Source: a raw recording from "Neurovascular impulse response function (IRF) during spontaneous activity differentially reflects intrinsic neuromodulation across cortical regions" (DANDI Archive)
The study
The authors image the dorsal cortex of awake, head-fixed mice during spontaneous activity and ask whether the coupling between neuronal activity and blood vessels depends on neuromodulation and arousal, and how it differs across cortical regions.

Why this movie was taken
It is one of many such recordings, not chosen for what it shows, and may be uneventful. Female Thy1-jRGECO1a mouse, 123 days old, no stimulus. One of two imaged hemispheres, front up, midline at right. Four simultaneous panels of the same field, left to right: neuronal calcium (jRGECO1a, -4.5 to +12.1% dF/F), norepinephrine (GRAB-NE, -5.3 to +4.6% dF/F), total hemoglobin (blood volume, -1.8 to +3.3 uM), deoxyhemoglobin (-5.6 to +4.7 uM); brighter means more. These are processed change-from-baseline movies, lightly smoothed, 2 frames averaged (about 0.2 s per frame), 0 to 37.4 s; black is outside the brain mask. Single cells are not resolved; scale not recorded. Vessel outlines or dimming in panels 1-2 can be artefacts. Pupil (run median 0.36 of eye diameter) was about 0.38 at first, 0.46-0.48 at 7.5-13.5 s, then 0.33-0.39 from 15 s. Whisking was low, averaging at most 0.22 (9-10.5 s; run maximum 1.00).

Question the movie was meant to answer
How do calcium, norepinephrine and hemoglobin signals vary over time and across the cortex, and how do they relate to each other and to pupil size and whisking?

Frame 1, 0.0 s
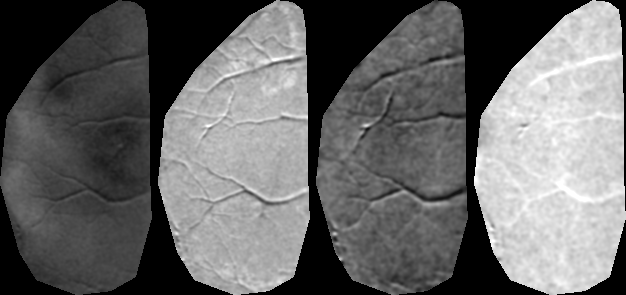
The system is one hemisphere of dorsal cortex in an awake mouse, where neurons, noradrenergic input and blood vessels interact. Thy1-driven jRGECO1a reports pooled calcium, and so spiking and dendritic activity, mainly in excitatory neurons. GRAB-NE reports norepinephrine released by locus coeruleus axons, which typically rises with arousal. In cortex generally, active neurons and glia relax arteriolar muscle within about a second; blood volume rises and inflow outpaces oxygen use, washing out deoxyhemoglobin. Norepinephrine can modify this by changing neuronal activity and by constricting vessels directly. The recording asks how these links shift as spontaneous arousal varies.

At the start the cortex is fairly quiet and less oxygenated than its average. Calcium sits near or below baseline, lowest in a medial area behind mid-hemisphere and slightly higher along the lateral margin. Norepinephrine is modestly above baseline almost uniformly, with the pupil near its median. Total hemoglobin is close to baseline while deoxyhemoglobin is high everywhere, most clearly along the large vessels running toward the midline, probably veins; oxygenated hemoglobin must therefore be low. Inflow has probably been weak over the preceding seconds, though one frame cannot show that. Paired dark and light vessel edges suggest slight tissue movement rather than local signalling.

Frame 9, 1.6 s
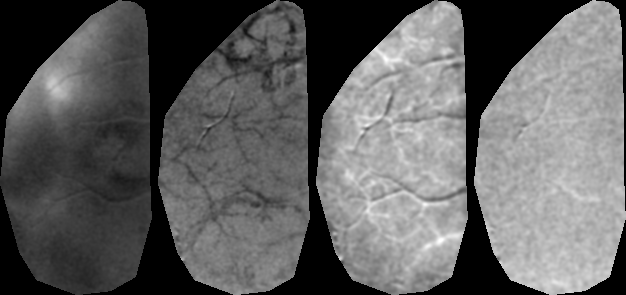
The cortical vessels are now filling and the tissue is reoxygenating, while neuronal activity moves in brief local bursts. Calcium flares in the mid-lateral cortex, probably somatosensory, at about 0.6 s and fades by 1.0 s; a separate anterolateral focus then appears, dips and is strongest now.

Total hemoglobin rises first near the mid-lateral burst and in front, then almost everywhere, with fine branching vessels, probably dilating arterioles, standing out. The back of the hemisphere dips before joining. Deoxyhemoglobin falls broadly after about 1 s but stays above baseline, so fresh inflow is beginning to correct the earlier deficit.

Calcium remains low medially even as blood volume rises there, so local firing at that moment cannot explain the whole response; delayed responses to earlier activity or a shared vascular drive are possible. GRAB-NE swings from about 1% above baseline to 2% below in step with the filling. Waning constriction might help, but so close a mirror of blood volume, with a dark frontal vessel network, points mainly to hemoglobin absorption.

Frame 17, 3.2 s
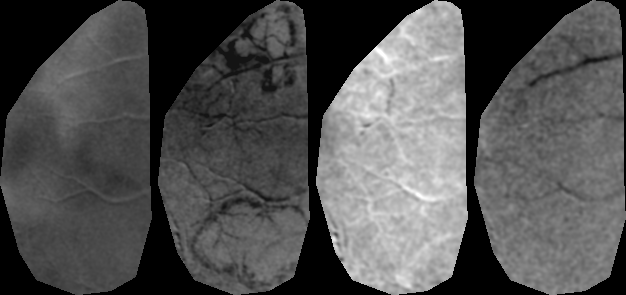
The cortex is now being flushed with oxygenated blood, most clearly in front, where local firing came first. Anterolateral neurons stay active to 1.8 s, joined briefly by a patch on the lateral margin. Calcium spreads more diffusely through anterolateral cortex at 2.0-2.2 s and largely subsides by 2.4 s; the lateral margin then drops below baseline.

Total hemoglobin rises most strongly over that anterolateral territory at 2.2-2.8 s, a little over a second after firing began there at 1.0 s, as expected if active neurons are dilating nearby arterioles. By 3.0 s blood volume is high nearly everywhere, so a broader drive probably contributes too.

Deoxyhemoglobin falls in turn: the large frontal vessel running toward the midline drops progressively from 2.2 s, then the tissue falls below baseline. This washout supports its identity as a vein draining oxygen-rich blood. GRAB-NE dims most in frontal cortex, but the match with blood volume suggests hemoglobin absorption, so a norepinephrine decline remains uncertain.

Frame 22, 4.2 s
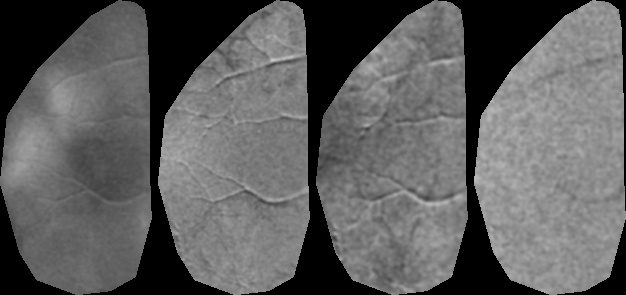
The flush of oxygenated blood is ending: deoxyhemoglobin reaches its low at about 3.4 s, then reaccumulates as vessels empty back toward baseline and neurons keep using oxygen. Total hemoglobin falls first anterolaterally, from 3.2 s, about 0.8 s after neurons there fell quiet at 2.4 s, and along the lateral margin, where calcium had been lowest; by 4.0 s it is near baseline across the hemisphere. The early anterolateral loss fits the end of local dilation, but so broad and fast a reversal suggests a shared vascular or systemic drive as well. Deoxyhemoglobin climbs back to baseline by 4.2 s, while the frontal vein stays low longer and fades last, as expected if it is still draining earlier, oxygen-rich blood.

Neurons do not follow this decline. The anterolateral focus reactivates at 3.6-3.8 s, dips as a medial arc falls quiet at 4.0 s, then returns at 4.2 s with strong lateral firing. Any vascular response to this burst should come later.

GRAB-NE recovers to within 1% of baseline as blood volume falls, strengthening the view that its earlier dimming was largely hemoglobin absorption.

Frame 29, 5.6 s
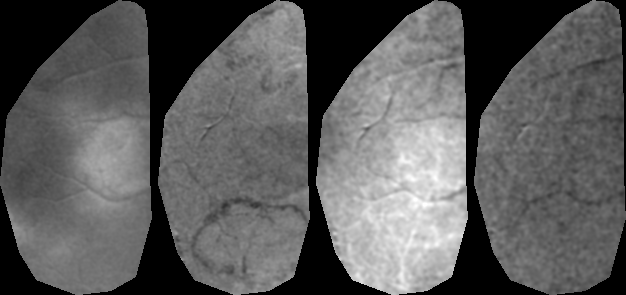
Activity has shifted into the medial cortex, and a second wave of inflow has begun reoxygenating the hemisphere. After the lateral burst collapses at 4.4 s, neurons in the previously quiet medial area, perhaps trunk or hindlimb somatosensory cortex, fire briefly at 4.8 s, dip at 5.2 s, then raise calcium strongly by 5.6 s.

Total hemoglobin rises only modestly anterolaterally at 4.6-4.8 s, a possible response to the earlier burst, then climbs steeply over medial and posterior cortex from 5.2 s. The medial overlap fits local coupling to the first flare, but posterior vessels fill just as much where calcium is weaker, so a shared drive probably adds to it.

Deoxyhemoglobin accumulates until about 4.8 s, then falls below baseline. The rear transverse vessel stays high at 5.2 s before dropping, as expected of a vein still draining older blood.

GRAB-NE shows no clear rise. Its dark posterior loop is vessel-like and may reflect absorption by a superficial, perhaps meningeal, vessel rather than norepinephrine loss.

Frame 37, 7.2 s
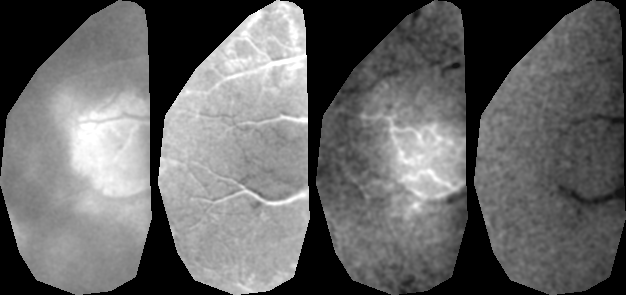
The cortex is entering an aroused, broadly active state, yet only the medial area gains blood. Medial neurons raise calcium by 5.8 s to about 10% above baseline and hold it, within a fairly sharp boundary that suggests a functional area, probably trunk or hindlimb cortex; sustained input from body movement is possible, but not shown. Calcium also climbs more slowly everywhere else, reaching about 4% by 7.2 s, though scattered light may add to this near the medial area.

Total hemoglobin is high almost everywhere at 5.8 s, then falls outside the medial territory despite that activity. By 7.0-7.2 s, branching vessels, probably dilated arterioles, stand out within it. Deoxyhemoglobin reaches its broad low around 6.2 s, then partly recovers, but stays low in the medial tissue and the rear transverse vein, consistent with continued washout and drainage there.

GRAB-NE rises from about 6.2 s, most in front, as the recorded pupil begins to dilate. Falling hemoglobin absorption contributes, but medial GRAB-NE also rises slightly while that tissue is full of blood, so some release is likely. Constriction by norepinephrine could explain why active cortex outside the medial area loses blood. Vessel-shaped GRAB-NE changes are probably optical.

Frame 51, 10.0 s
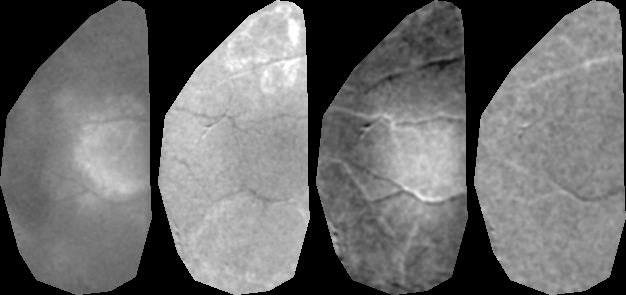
Hemisphere-wide activity peaks and ends, and the medial vascular response outlasts it. Calcium is raised everywhere, with the medial area above 10%, and at 8.6 s it peaks in frontal and lateral cortex too before collapsing by 9.0-9.4 s, leaving a weak medial rim that partly revives by 9.8-10.0 s.

Blood volume peaks in the medial tissue around 8.2 s. Its branching vessels, and a probable feeding artery entering from the lateral side, stand out until 9.0-9.6 s, then fade into a diffuse patch. Outside this area the calcium peak brings almost no filling: anterolateral neurons reach about 6%, as in the burst near 1-2 s, but their territory stays near or below baseline volume. Deoxyhemoglobin stays low through 8.6 s in the medial tissue and the middle and rear transverse veins, supporting drainage of surplus oxygen, before returning to baseline; the abrupt straight-edged drop beside the midline at 7.4-7.8 s is an artefact.

GRAB-NE rises by 8.6-9.0 s, during pupil dilation, and remains elevated as calcium falls. It is above baseline even over the blood-filled medial area, where absorption should have dimmed it, which favours real norepinephrine release; constriction could help explain the missing frontal and lateral filling.

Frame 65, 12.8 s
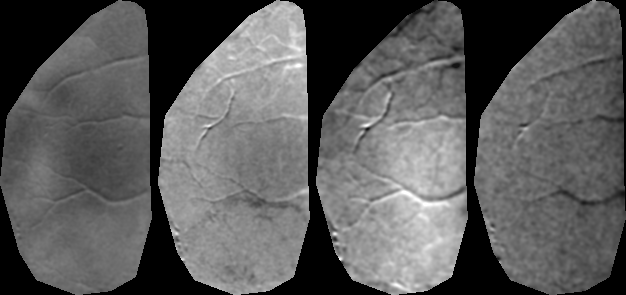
The cortex pauses, then hands activity from medial to posterior and lateral neurons, with posterior vessels filling afterwards. Calcium falls nearly everywhere by 11.0 s, the posterior pole excepted. A small focus at the medial area's lateral edge fires at 11.4 s, and by 11.8 s both that area and posterior cortex, probably visual, are active. Both subside by 12.4 s as lateral neurons become active.

Medial blood volume stays high through the pause and broadens at 11.4 s, consistent with slow vascular recovery from earlier firing. Posterior volume dips at 11.8 s during the burst, then rises strongly by 12.8 s, a delay of about 1 s that fits local coupling. Deoxyhemoglobin falls from 11.8 s, lowest along the rear vein, suggesting renewed washout; its fall in blood-poor frontal cortex may instead reflect less blood there.

GRAB-NE dips to about baseline at 11.2-11.6 s as blood volume rises, rebounds to nearly 2% at 11.8-12.2 s as volume falls, then drops again with the posterior filling. Absorption therefore explains most of these swings, and norepinephrine probably stays raised while the pupil remains dilated.

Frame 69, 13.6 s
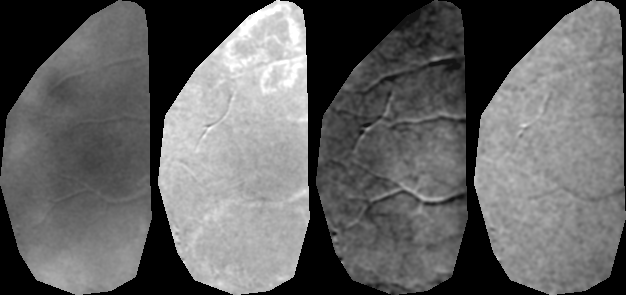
The cortex abruptly loses blood volume and oxygenation while lateral and posterior neurons are still firing. Total hemoglobin falls steeply after 13.0 s, first laterally and in front. By 13.6 s the posterior response has collapsed and the medial patch is only a faint remnant. Deoxyhemoglobin climbs everywhere from about 13.2 s, so oxygenated blood must be dropping. The rear transverse vein stays low longest, as expected while it drains earlier, oxygen-rich blood.

Local calcium does not explain the loss. Activity along the lateral margin at 13.0-13.2 s gives way to an anterolateral focus and the posterior pole at 13.4 s, then weakens, while the medial area stays quiet. Any dilation from this firing could still follow.

GRAB-NE rebounds across the hemisphere, most in front, as a mirror of the volume loss, so unmasking by lost hemoglobin explains much of this step. It still ends higher than absorption alone would give, with the pupil only beginning to shrink, so norepinephrine is probably still raised and constriction driven by it is plausible. The bright frontal loops are probably optical or from meningeal vessels.

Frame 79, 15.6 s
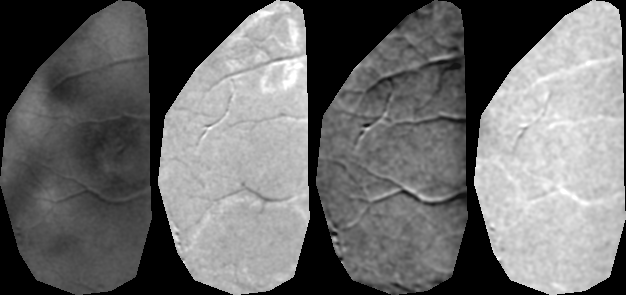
The hemisphere is now in a blood-poor, increasingly deoxygenated state while lateral neurons keep firing in separate brief flashes. Posterolateral and mid-lateral neurons raise calcium at 14.0-14.2 s, the lateral margin flares strongly at 14.6 s, and a site farther forward fires at 15.0 s and again at 15.4 s. Between flashes, at 14.8 and 15.2 s, the whole margin drops to or below baseline. The sites advance, but these gaps argue against one continuous travelling wave; separate inputs, or a rhythm of about 2-3 per second, near the limit this sampling can show, fit better. By 15.6 s only weak lateral and posterolateral foci remain, with a faint spot inside the quiet medial area.

Total hemoglobin stays low, with only a slight posterior recovery at 14.6-15.0 s, about 1 s after posterior firing. The stronger lateral flare brings no clear local filling a second later, so low inflow probably masks or opposes coupling. Deoxyhemoglobin levels off at 14.0-14.8 s, then climbs steeply after 15.0 s, and the transverse veins turn high, consistent with draining oxygen-depleted blood.

GRAB-NE falls after 14.2 s without a matching blood-volume rise, favouring real norepinephrine decline as the pupil constricts; constriction may outlast it.

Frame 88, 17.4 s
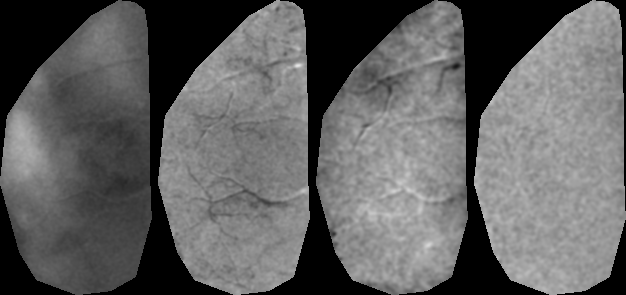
The hemisphere is refilling with oxygenated blood, even though its neurons are mostly quiet. After a brief lateral calcium focus at 16.0 s, activity sinks by 16.4 s, lowest anterolaterally and around the medial area. Total hemoglobin nevertheless rises through mid-hemisphere from about 16.0 s. Posterior cortex first loses volume, then fills by 17.2 s, with branches around the rear transverse vein standing out.

Deoxyhemoglobin falls to near baseline, and that vein stays high until 16.8 s, as expected while it drains older blood. Anterolateral cortex stays blood-poor at 17.2-17.4 s, about a second after its calcium low, so local coupling probably shapes a broader inflow.

GRAB-NE falls back to about baseline. Relaxing norepinephrine-driven constriction could help this refill, but returning hemoglobin absorbs light too, and the darkened vessel branches are probably optical.

Lateral neurons begin firing again at 17.2 s and flare strongly by 17.4 s, too late to have caused this filling.

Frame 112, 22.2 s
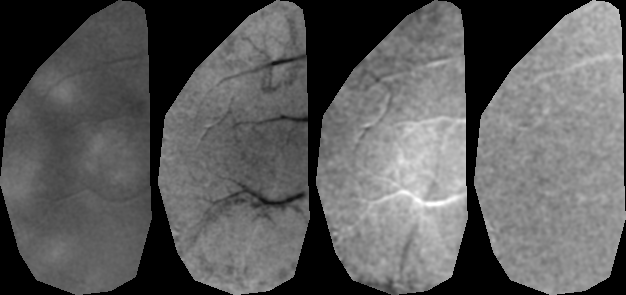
The hemisphere empties and refills once more, and anterolateral and medial cortex show local coupling in opposite directions. After the lateral flare, calcium forms a band beside the quiet medial area at 18.2 s. Blood volume is broadly high at 19.0 s, including in the transverse veins, and deoxyhemoglobin is lowest at about 19.6-19.8 s, with those veins low, as expected of a delayed washout.

A second lateral calcium flare at 19.8-20.0 s ends abruptly: at 20.2 s neurons fall silent across the whole front and anterolateral part of the hemisphere, and much of the lateral margin stays suppressed despite mid-lateral and frontal-medial firing at 20.6 s. Blood volume sinks to its low at 21.0 s, deepest anterolaterally, about 0.8 s after that silence, which fits withdrawal of local dilation. The posterior pole empties too without such a silence, so a shared vascular drive is also likely. Deoxyhemoglobin peaks at 21.4 s.

Medial neurons become active by 21.4-21.6 s, and by 22.2 s volume is highest over that territory while deoxyhemoglobin falls steeply. The frontal vein stays high, still draining older blood. GRAB-NE shows no sustained rise, consistent with the small pupil; its dark vessels track blood volume and are probably absorption.

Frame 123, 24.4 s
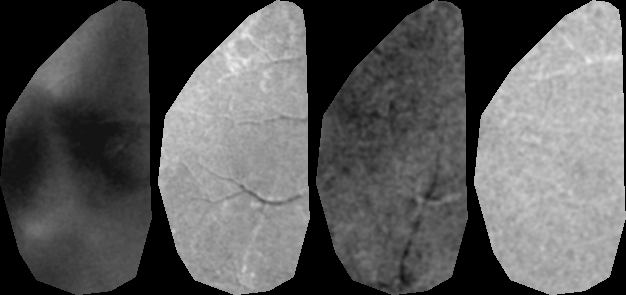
The medial area completes another local vascular response, then the whole hemisphere loses blood and part of its neuronal population falls silent. Weak medial calcium lasts to about 22.8 s, and blood volume stays high over the same territory until about 23.2 s, while anterolateral cortex empties first. Deoxyhemoglobin is low from 22.6 s, with the rear vein lowest, supporting its drainage of the flushed tissue. By 24.4 s the medial patch is gone and deoxyhemoglobin is high everywhere. A posterior front-to-back vessel, dark earlier, loses more volume from 23.8-24.0 s as posterior cortex empties; its narrow, symmetrical loss suggests a constricting artery rather than tissue movement.

Anterolateral neurons fire at 23.2 s and posterolateral neurons at 23.6 s. At 23.8 s medial calcium plunges while the anterolateral focus brightens; posterolateral firing at 24.0 s briefly interrupts this, and by 24.4 s calcium is deeply low along the lateral margin and around the medial area. Less absorption by hemoglobin would brighten the signal, so this silence is probably real, perhaps a Down-like state during low arousal.

GRAB-NE rises mainly where volume falls and the pupil stays small, so much of it is probably unmasking.

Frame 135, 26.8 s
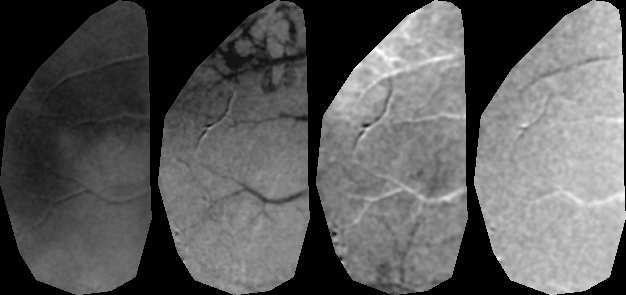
The hemisphere passes its deoxygenation peak and refills from the front, apparently starting in cortex that had escaped the silence. While medial and lateral neurons are quiet, anterolateral neurons stay relatively active at 24.8 s and again at 25.4 s. Total hemoglobin rises first over that territory at 25.2-25.6 s and is strongest there by 26.2-26.4 s. A delay of about one second fits local coupling, although the broader filling again suggests a shared drive.

Deoxyhemoglobin is highest around 25.2-25.4 s, then falls. By 26.4-26.8 s the frontal vein has dropped while the rear transverse vein stays high, so drainage of oxygen-poor blood clears first where inflow began.

Medial neurons remain suppressed until about 26.0 s and recover by 26.6-26.8 s, after brief posterolateral and anterolateral activity; lateral neurons fall low again. Medial cortex stays the least filled mid-hemisphere tissue, as expected after its silence.

GRAB-NE dims mainly in blood-filled frontal cortex, where its sharp vessel-like network favours absorption. The posterior front-to-back vessel recovers its blood by 25.6 s, then empties again at 26.4 s with the surrounding posterior dip, as a vessel changing its own tone or filling would.

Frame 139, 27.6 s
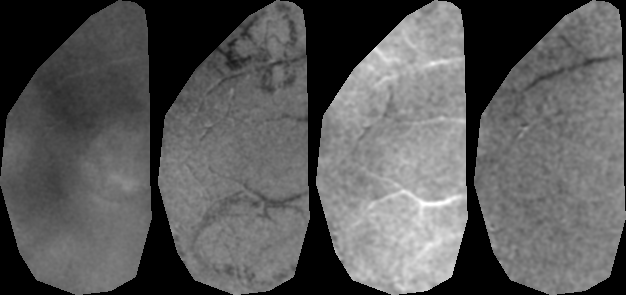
The wave of fresh inflow now reaches the medial and posterior cortex, so oxygen recovery sweeps the whole hemisphere from front to back. At 26.8-27.0 s blood volume is still high in front but low in a patch of medial cortex, about a second after neurons there were suppressed, which fits local coupling delaying its refill. That patch fills by 27.4 s, and by 27.6 s posterior tissue and the rear transverse vein are blood-rich. Deoxyhemoglobin falls quickly everywhere, slightly below baseline. The rear vein loses its excess by 27.4 s, later than the frontal vein, as expected if it was still draining older blood.

Neurons restart as this happens: the medial area dips again at 27.2 s while the lateral margin fires, then medial and posterior neurons become active by 27.4 s. This is too late to have driven the filling, so a shared vascular drive is likely.

GRAB-NE shows no rise. Its dark vessel network fades in front and appears posteriorly as blood arrives, supporting absorption.

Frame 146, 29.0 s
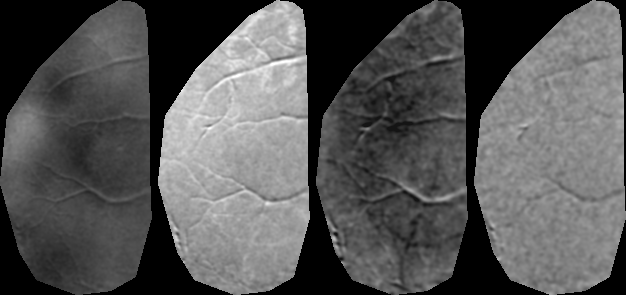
The hemisphere abruptly loses its fresh blood, and the medial cortex holds on longest in mid-hemisphere, about a second after its neurons fired. Medial calcium fades by 28.0 s, yet blood volume stays high there while anterolateral cortex empties by 28.4 s; that fits local dilation briefly resisting a broader decline. By 29.0 s volume is low nearly everywhere, the rear transverse vein least so. A branched, blood-poor vessel tree reappears in posterior cortex, as at 24.4 s, again as the tissue around it empties; an emptying or constricting arterial tree is plausible.

Deoxyhemoglobin is lowest at 28.0 s, when the flush is complete, then climbs, reaching just below baseline by 29.0 s. The rear vein dips after the frontal one, consistent with the flush having arrived there later, though paired edges make this less certain.

Lateral neurons dip at 28.4 s, then flare by 28.6-28.8 s, too late and too local to explain the loss.

GRAB-NE rises broadly, most in front and laterally, and its dark networks vanish. With the pupil small, unmasking by lost hemoglobin probably dominates; some norepinephrine-driven constriction remains possible.

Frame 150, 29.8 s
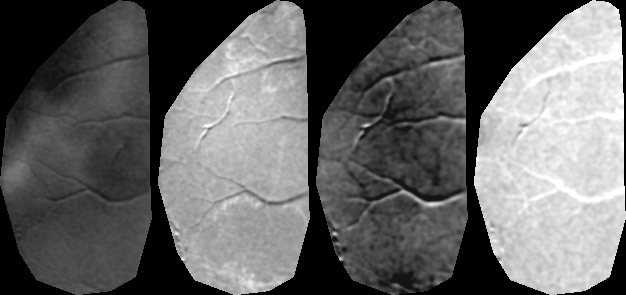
The hemisphere is running down its oxygen: blood volume stays low while deoxyhemoglobin climbs steadily from about baseline at 29.0-29.2 s to more than 3 uM above it by 29.8 s. With little fresh inflow, continued neuronal oxygen use would produce this. The transverse veins switch from low or neutral to strongly high, the rear one having been the last to lose its earlier flush, so they now probably drain oxygen-depleted blood.

Neurons stay active into this shortage. The medial area flares briefly at 29.2 s, then the lateral focus peaks farther back along the margin at 29.4 s and collapses by 29.6 s, leaving a narrow band between the two territories and a weak remnant, while anterolateral calcium falls deeply. Lateral cortex is less blood-poor and accumulates less deoxyhemoglobin at 29.6-29.8 s, about a second after its 28.8 s flare, suggesting weak local coupling against a shared vascular decline, although this margin swings less than other cortex in most cycles. A response to the medial flare has not appeared.

GRAB-NE peaks at about 29.4 s, close to the lowest blood volume, then eases as volume stops falling, so absorption accounts for it; the bright frontal loops remain probably optical.

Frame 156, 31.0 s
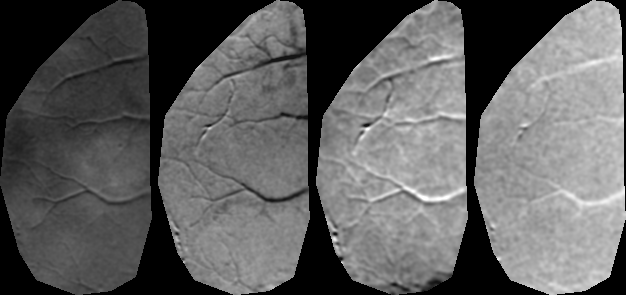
The hemisphere begins another broad refill, reversing the oxygen shortage, while neuronal activity passes from lateral to medial cortex. The lateral focus moves inward and backward by 30.0 s and forms an oblique band by 30.2 s. The lateral margin then falls quiet as medial neurons become active at 30.4-30.6 s, before fading. Spread between neighbouring areas is plausible, but separate inputs could look the same.

Total hemoglobin creeps up from about 29.8 s, before the medial activity, and is high across most of the hemisphere by 30.8-31.0 s. Lateral cortex returns to baseline first and anterolateral cortex, the most suppressed, last, so recent firing may bias the start, but the later filling is broad and a shared vascular drive again fits better than local coupling alone. The posterior pole lags.

Deoxyhemoglobin peaks at 30.0 s, then falls toward baseline; the frontal and rear veins remain higher than tissue, consistent with draining older, oxygen-poor blood.

GRAB-NE declines, with the frontal vein and its branches darkening as blood returns. Absorption probably dominates, though relaxing norepinephrine-driven constriction could contribute.

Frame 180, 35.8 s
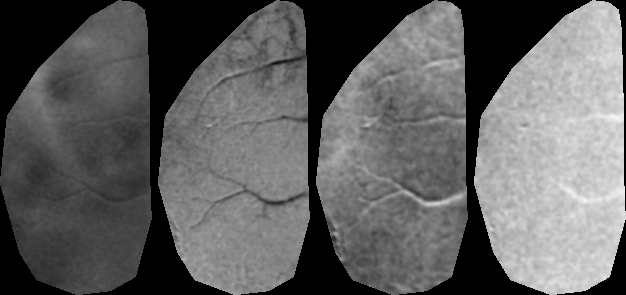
The hemisphere completes one more flush of oxygenated blood, loses it, refills partly and sags again, with lateral cortex following its own firing. At 31.8 s blood volume is high over medial and posterior cortex, deoxyhemoglobin is low and the transverse veins have cleared, while neurons are quiet nearly everywhere. By 32.6 s volume has collapsed, deepest laterally, even as posterolateral neurons burst. At 33.0-33.2 s calcium drops across lateral and medial cortex, and deoxyhemoglobin peaks at 33.2 s, as oxygen use outpaces weak inflow. A partial refill, first anterolateral, brings deoxyhemoglobin back to baseline by 34.4 s.

Lateral neurons fire at 34.4-34.6 s, then flare much more strongly at 35.2 s, reaching about 7-8%. By 35.8 s lateral cortex is relatively blood-rich while medial cortex, with a ring of suppressed calcium at 35.0 s, is blood-poor, which fits local coupling delayed by about a second. Posterior volume likewise dips at 35.0-35.2 s after low calcium there at 33.4-33.8 s, and the vessel tree reappears. Deoxyhemoglobin is high again by 35.8 s, so even lateral filling is not yet meeting demand.

GRAB-NE brightens at 32.6 s most where blood is lost, then settles back; with a small pupil, unmasking is likelier than release.

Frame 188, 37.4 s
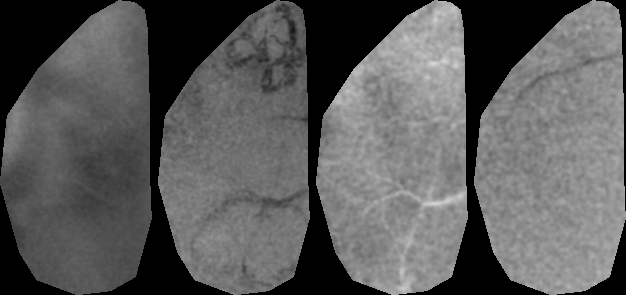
The hemisphere refills and reoxygenates once more, and the lateral cortex, which was already blood-rich, clears its deoxyhemoglobin first, by 36.4 s. This agrees with a delayed response to the strong 35.2 s flare, but lateral cortex also cleared early in refills near 25.6 and 33.6 s without such a flare before them, so a regional difference in supply may contribute. Total hemoglobin rises nearly everywhere by 36.4 s, most in front and anterolaterally, while medial and lateral neurons are suppressed, so a shared vascular drive probably adds to local coupling.

The frontal vein turns low from 36.8 s while the rear transverse vein stays high until then and clears by 37.2 s, repeating the front-to-back drainage order. A front-to-back posterior vessel, apparently the trunk of the tree that emptied earlier, fills from 36.4 s, so it is changing its blood content; it is probably an artery.

Posterolateral neurons burst at 36.6-36.8 s, then activity appears anterolaterally and along the lateral margin by 37.0-37.4 s, too late to have started the refill.

GRAB-NE dims as blood returns, with vessel-like loops in front and then posteriorly, so absorption probably dominates.

